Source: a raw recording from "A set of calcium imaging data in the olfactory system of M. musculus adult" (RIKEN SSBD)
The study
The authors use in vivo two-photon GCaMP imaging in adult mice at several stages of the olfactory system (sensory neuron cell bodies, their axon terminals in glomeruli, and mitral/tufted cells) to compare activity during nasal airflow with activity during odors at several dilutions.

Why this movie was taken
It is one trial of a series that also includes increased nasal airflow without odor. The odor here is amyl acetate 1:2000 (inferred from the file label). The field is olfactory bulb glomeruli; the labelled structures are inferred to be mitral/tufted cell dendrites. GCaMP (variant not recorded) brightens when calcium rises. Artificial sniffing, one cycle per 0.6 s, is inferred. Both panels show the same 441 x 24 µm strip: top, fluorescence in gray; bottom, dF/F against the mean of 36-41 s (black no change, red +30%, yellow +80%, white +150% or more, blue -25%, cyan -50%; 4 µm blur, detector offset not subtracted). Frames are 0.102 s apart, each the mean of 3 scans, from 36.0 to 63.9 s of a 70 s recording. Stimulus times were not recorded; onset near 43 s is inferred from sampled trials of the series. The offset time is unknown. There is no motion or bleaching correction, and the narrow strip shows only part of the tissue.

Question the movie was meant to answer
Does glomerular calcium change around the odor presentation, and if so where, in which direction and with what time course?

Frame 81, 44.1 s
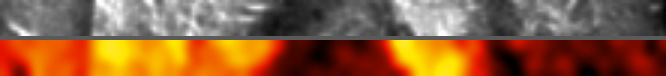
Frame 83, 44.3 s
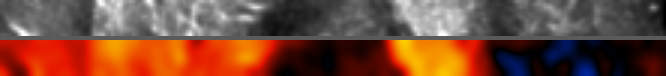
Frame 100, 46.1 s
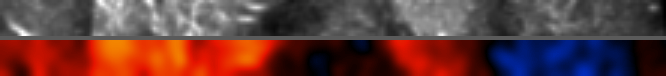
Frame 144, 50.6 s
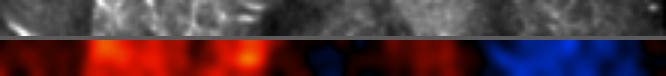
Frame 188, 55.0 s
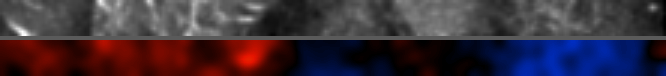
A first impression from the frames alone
Suppression holds or deepens while the excited neighbours fade. Seen: from about 46 to 54 s the textured and uniform patches lose most of their excitation, yet the branching patch stays suppressed and is among its deepest around 53.5 s. Inference: inhibition proportional to ongoing activity of these visible neighbours would be expected to weaken. The mismatch favours lost sensory input, a slow presynaptic effect, persistent interneuron firing, or an active glomerulus outside the strip. It also weakens the simple idea that the release near 56 s follows from the textured patch falling silent.

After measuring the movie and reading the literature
Suppressed glomerulus stays low while excited neighbours fade
In one odor trial in one mouse, one patch of the olfactory bulb stayed quieted for about 10 seconds even though excitation of its visible neighbours fell by roughly half or more; whether it also became slightly quieter cannot be separated from a slow dimming seen across the strip.

Three tests the mechanism needs could not be run: repeated odor trials, imaging of sensory input to this glomerulus, and a wider field. The test of deepening came out against it. What follows concerns one patch in one odor trial, with one airflow trial for comparison.

During about 12 s of amyl acetate (timing inferred), three labelled patches, probably mitral/tufted tufts in glomeruli, stay excited but fade. The branching patch is briefly excited, then suppressed. All 17 sniff cycles from 45 s lie below its lowest baseline cycle, and none of 11 after the odor does. Between 45-48 s and 52-55 s the textured patch fell from 0.38 to 0.14 and the uniform from 0.25 to 0.04, while the branching patch went from -0.139 to -0.177. So suppression holds.

Deepening is unsafe. Middle patch, gap, vessel and edge sank equally fast, and subtracting any leaves no deepening. These references carry some neighbour signal, so subtraction may over-correct.

Could processing create this? The dF/F conversion, blur, three-scan averaging and absent bleaching correction can yield a slow slope like the deepening; scattered light from neighbours and the unsubtracted detector offset can alter depth. They do not readily produce a sharply bounded drop that returns to +0.02, with image shift at most 0.1 pixel. The excerpt ends at 63.9 s.

Inhibition proportional to the visible neighbours predicts shrinkage to -0.06 to -0.095 and fits worse than a constant. It is not excluded: with an edge or gap reference weighted about two, it fits as well as a step. A saturating inhibition gated by weak neighbour activity also fits (R2 0.88-0.90). Hence the reader's doubt that release follows the textured patch falling silent goes too far: half-release at 56.2 s trails textured half-decay by 0.5 s.

With airflow the patch is again suppressed (13 of 17 cycles), and stays about -0.2 after the neighbours go quiet. Part is field-wide: after subtraction -0.07 to -0.15 remains. Uniform activity did not fade cleanly there, so this supports dissociation from the visible neighbours but is not a repeat.

Cause is untested. Sniff modulation persists at 60-67% of baseline, so input is not abolished, yet reduced drive remains possible: published mitral/tufted suppression is usually mirrored in glutamate (PMC8059884). The nearest paper opened, PMC8474650, already reports stable suppressed areas beside adapting glomeruli across repeated odors. What is left is the time course within a single presentation. The source paper could not be read.

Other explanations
1. True patch-specific deepening. For: raw slope -0.0049/s (p=0.011, AR-adjusted se 0.0020) and 38 of 38 columns; references may over-correct. Against: slope vanishes against 4 of 4 references; baseline slope was already -0.0059 +/- 0.0034/s. About 0.2.
2. Inhibition strictly proportional to visible neighbours. For: onset and release match; fits with a strongly weighted edge or gap reference. Against: predicts late depth -0.06 to -0.095 where -0.177 is seen; in the airflow trial raw k is negative. About 0.15.
3. Lost or antagonised sensory input. For: published MT suppression is usually mirrored in glutamate (PMC8059884); similar suppression with airflow. Against: the patch is first excited (about +0.5), and sniff modulation survives at 60-67% of baseline, so input is not abolished. Untested directly. About 0.35.
4. Inhibition carried over for several seconds by persistent firing or a slow presynaptic effect. Against: fast release in the odor trial; low-pass models with tau 4 and 8 s from textured fit worse (R2 0.82, 0.49, against 0.94 at 0.3-1 s). Against that rejection: driven from uniform, tau of 1-4 s fits best (0.88-0.90), and airflow suppression lasts past the stimulus. About 0.15.
5. Bleaching, motion or focus creating the suppression. Against: full return, shift at most 0.1 px. Below 0.03.
6. Active glomerulus outside the strip: untestable here.
Items overlap; probabilities need not sum to 1.

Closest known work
Nearest: PMC8474650 (passages opened). Mouse mitral/tufted imaging: glomerular centres decline over repeated odor pulses while suppressed regions 'did not notably change'. Same: stable suppression beside adapting excitation. Differs: repeated pulses and diffuse wide-field areas; here one sustained presentation and one resolved patch.
PMC8059884 (passages opened): suppressed MT calcium nearly always accompanied by suppressed glutamate. Differs: input measured, 3-4 s odors.
PMC11908152 (passages opened): suppression scales with excitation across concentrations, fitted by a sigmoid; differs: not time within a trial.
PMC5719977 (passages opened): mitral-cell responses to a 40 s odor fall to about half by 15 s; differs: cell bodies, fate of suppressed responses not in the passages read.
PMC13116878 (passages opened): ongoing glomerulus-specific activity permits graded decreases.
Economo et al. 2016 (PMC6474342): not open.
Left as new: only the within-presentation time course in one patch, with an airflow comparison.

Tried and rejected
Patch-specific deepening: not supported against 4 references, but these are contaminated, so unresolved rather than disproved. Motion, repeated frames, saturation: none that matter. Lagged correlations of branching with neighbours: positive at every lag 0-4 s, the wrong sign for tracking inhibition, but confounded by shared drift. Slow low-pass inhibition: worse for tau of 4 s or more from textured, not clearly so from uniform. Proportional fit with a free reference: good only with edge or gap at weights near 2, so not decisive. Choice of windows: 5 pairs tried; holding survives all, deepening does not. Could not be run: repeat odor trials, input imaging, wider field, detector-offset correction.

